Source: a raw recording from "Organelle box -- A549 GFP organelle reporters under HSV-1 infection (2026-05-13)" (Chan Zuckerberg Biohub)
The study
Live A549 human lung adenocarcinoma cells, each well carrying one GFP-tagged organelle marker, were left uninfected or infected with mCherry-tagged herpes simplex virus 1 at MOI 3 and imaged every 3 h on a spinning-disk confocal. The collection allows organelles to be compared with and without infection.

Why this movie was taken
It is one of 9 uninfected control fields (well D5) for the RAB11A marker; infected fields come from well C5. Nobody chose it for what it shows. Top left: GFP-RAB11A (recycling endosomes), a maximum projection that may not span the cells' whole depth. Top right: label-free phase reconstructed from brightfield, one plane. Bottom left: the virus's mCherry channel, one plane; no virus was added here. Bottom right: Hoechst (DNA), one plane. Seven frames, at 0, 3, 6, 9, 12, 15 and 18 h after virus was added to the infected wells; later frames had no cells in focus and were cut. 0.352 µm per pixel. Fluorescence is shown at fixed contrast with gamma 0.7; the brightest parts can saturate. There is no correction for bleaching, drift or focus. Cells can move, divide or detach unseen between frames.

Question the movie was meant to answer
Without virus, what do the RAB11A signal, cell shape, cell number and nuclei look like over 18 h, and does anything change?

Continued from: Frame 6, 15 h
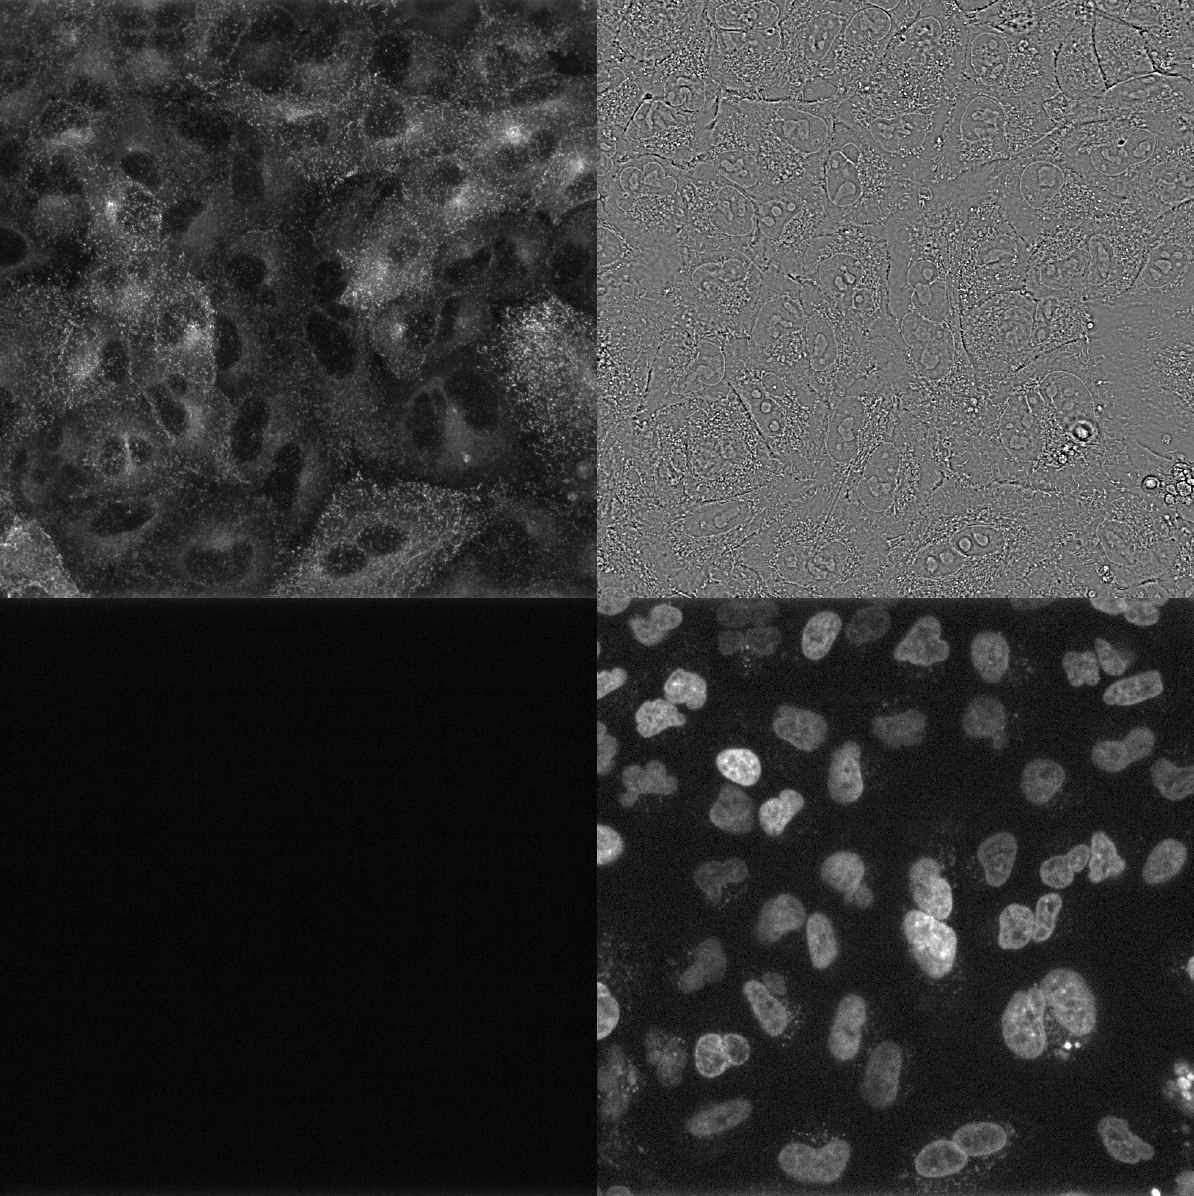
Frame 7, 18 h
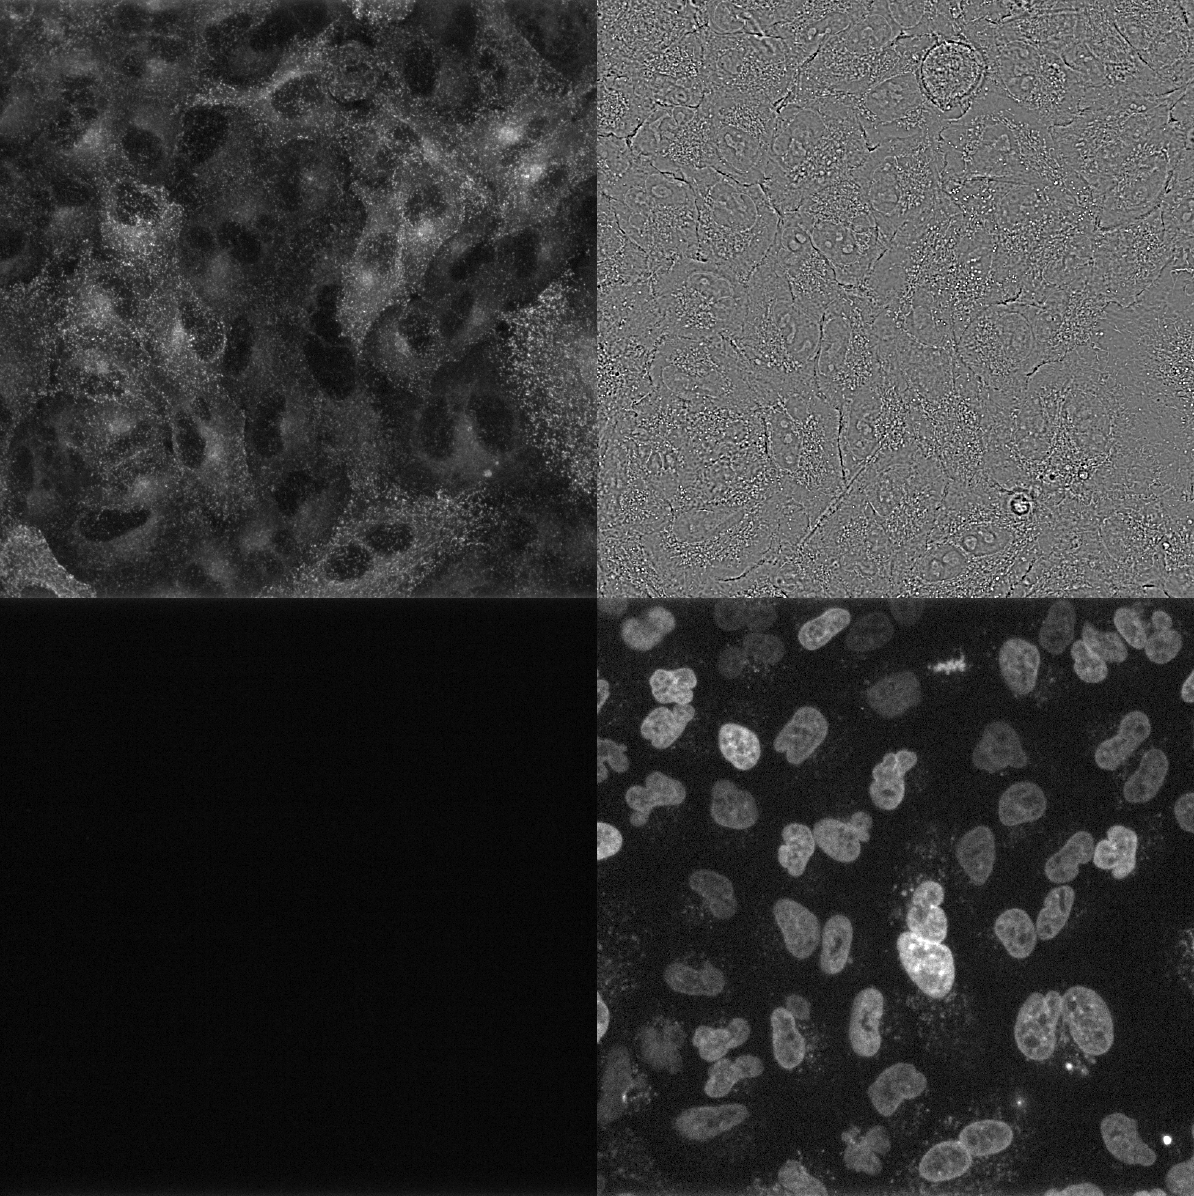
The uninfected sheet is still cycling, so the absence of mitotic plates at 15 h was only a lull. Near the top, a cell that was flat at 15 h has rounded into metaphase, probably the one with the irregular nucleus. Its RAB11A is in fine puncta through the cell and at its rim without a juxtanuclear pool, like the earlier mitotic cells. Its plate has ragged edges, so some chromosomes may not be fully aligned. At lower left, two lobed nuclei replace the single nucleus with its round satellite lobe, which had been followed since 0 h, so this cell most likely divided unseen within the interval. RAB11A puncta line the border between the two, and each nucleus has its own pool beside it, as expected if recycling compartments rebuild in each daughter.

The binucleate cell remains undivided, with a faint RAB11A focus still between its nuclei. It keeps its Hoechst grains and GFP spot; the spot coincides with a small round body and Hoechst signal, consistent with retained apoptotic material. The refractile body, if it is the same one, has moved away, so that piece was probably not engulfed. Most of the dead cell's remains have left view.

Over 18 h without virus, the culture fills gaps, divides, contains lobed and binucleate cells, and loses an occasional cell, while interphase RAB11A puncta and pools persist and mCherry stays dark.

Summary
These A549 cells recycle receptors and membrane through RAB11A vesicles, which appear as scattered puncta and, in some cells, juxtanuclear pools. Over 18 h the cells kept dividing and migrating, turning a patchy culture into a closed sheet: cell-free area fell from about 9–14% at 0 h to 3–4% at 3 h and almost nothing by 9 h. Rounded mitotic cells appeared at 0, 6, 9, 12 and 18 h, with a prophase or prometaphase cell at 3 h. They held chromosomes in plates or a rosette and carried diffuse or finely punctate RAB11A without a clear pool; in HeLa cells the RAB11 effector FIP3 is likewise cytosolic in metaphase and regathers at the centrosome by anaphase (PMC3310825). Between frames they respread, often leaving paired nuclei. A division between 15 and 18 h left RAB11A lining the new border and a pool beside each nucleus. One probable mitotic cell at 0 h became a binucleate cell by 6 h and remained undivided. A cell with a multilobed nucleus from 0 h contracted by 9 h and had broken into rounded bodies and condensed DNA by 12 h, probably by apoptosis. Lobed nuclei were common throughout.

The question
The movie answers this partly. Interphase RAB11A keeps its puncta and pools throughout (compare 0, 9 and 18 h). Mean RAB11A brightness over cells is flat here, but the brightest 0.1% falls by about a quarter; in three other fields of this well the mean also drops, by about 15–25% over 21 h, so some fading occurs without virus. Nuclear Hoechst fades by about 40% here and by 25–40% in those fields. Bleaching, focus, dye loss or cell mixing could cause either. Cells flatten and crowd together, apart from mitotic rounding. Visible nuclei rise from roughly 40 at 0 h to about 60 at 18 h; division contributes, but migration across the field edges prevents a growth rate. Nuclei range from oval to lobed, with mitoses in most frames and one probable death by 12 h. mCherry stays at background, whereas an infected field shows signal from 6–9 h. One field at 3 h intervals cannot give rates or exclude subtle RAB11A changes.

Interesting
1. The binucleate cell keeps two large nuclei from 6 to 18 h, with one RAB11A focus between them in every frame; the focus varies in brightness and is weakest at 15–18 h, but never disappears. Cytokinesis probably failed; I am fairly confident. A second flat, puncta-rich cell near the lower edge also has two nuclei in one cytoplasm, clearest from 12 h, so binucleation is not unique here. Tagged RAB11A could contribute, but this is a guess: it is loss of RAB11 or of FIP3–RAB11 binding that impairs the end of division in HeLa cells (PMC12395799, PMC3310825). Minute-scale imaging with tubulin and centrosome markers, and binucleation counts in parental cells, would test this.

2. Cytoplasmic Hoechst specks lie beside several nuclei from 0 h and become clearer around the giant cell by 15–18 h. They could be dye in lysosomes, mitochondrial DNA, mycoplasma or engulfed debris. The specks are clear; their identity is not. Lysosomal and mitochondrial markers plus mycoplasma PCR would separate these, before cytoplasmic DNA is interpreted in infected wells.

3. A flat cell at the right edge carries dense, dispersed RAB11A puncta from 0 to 18 h, and flat cells at the lower edge look similar. Higher expression is the simplest explanation, and altered recycling another; I am unsure which. Single-cell GFP quantification with a transferrin recycling assay would help.

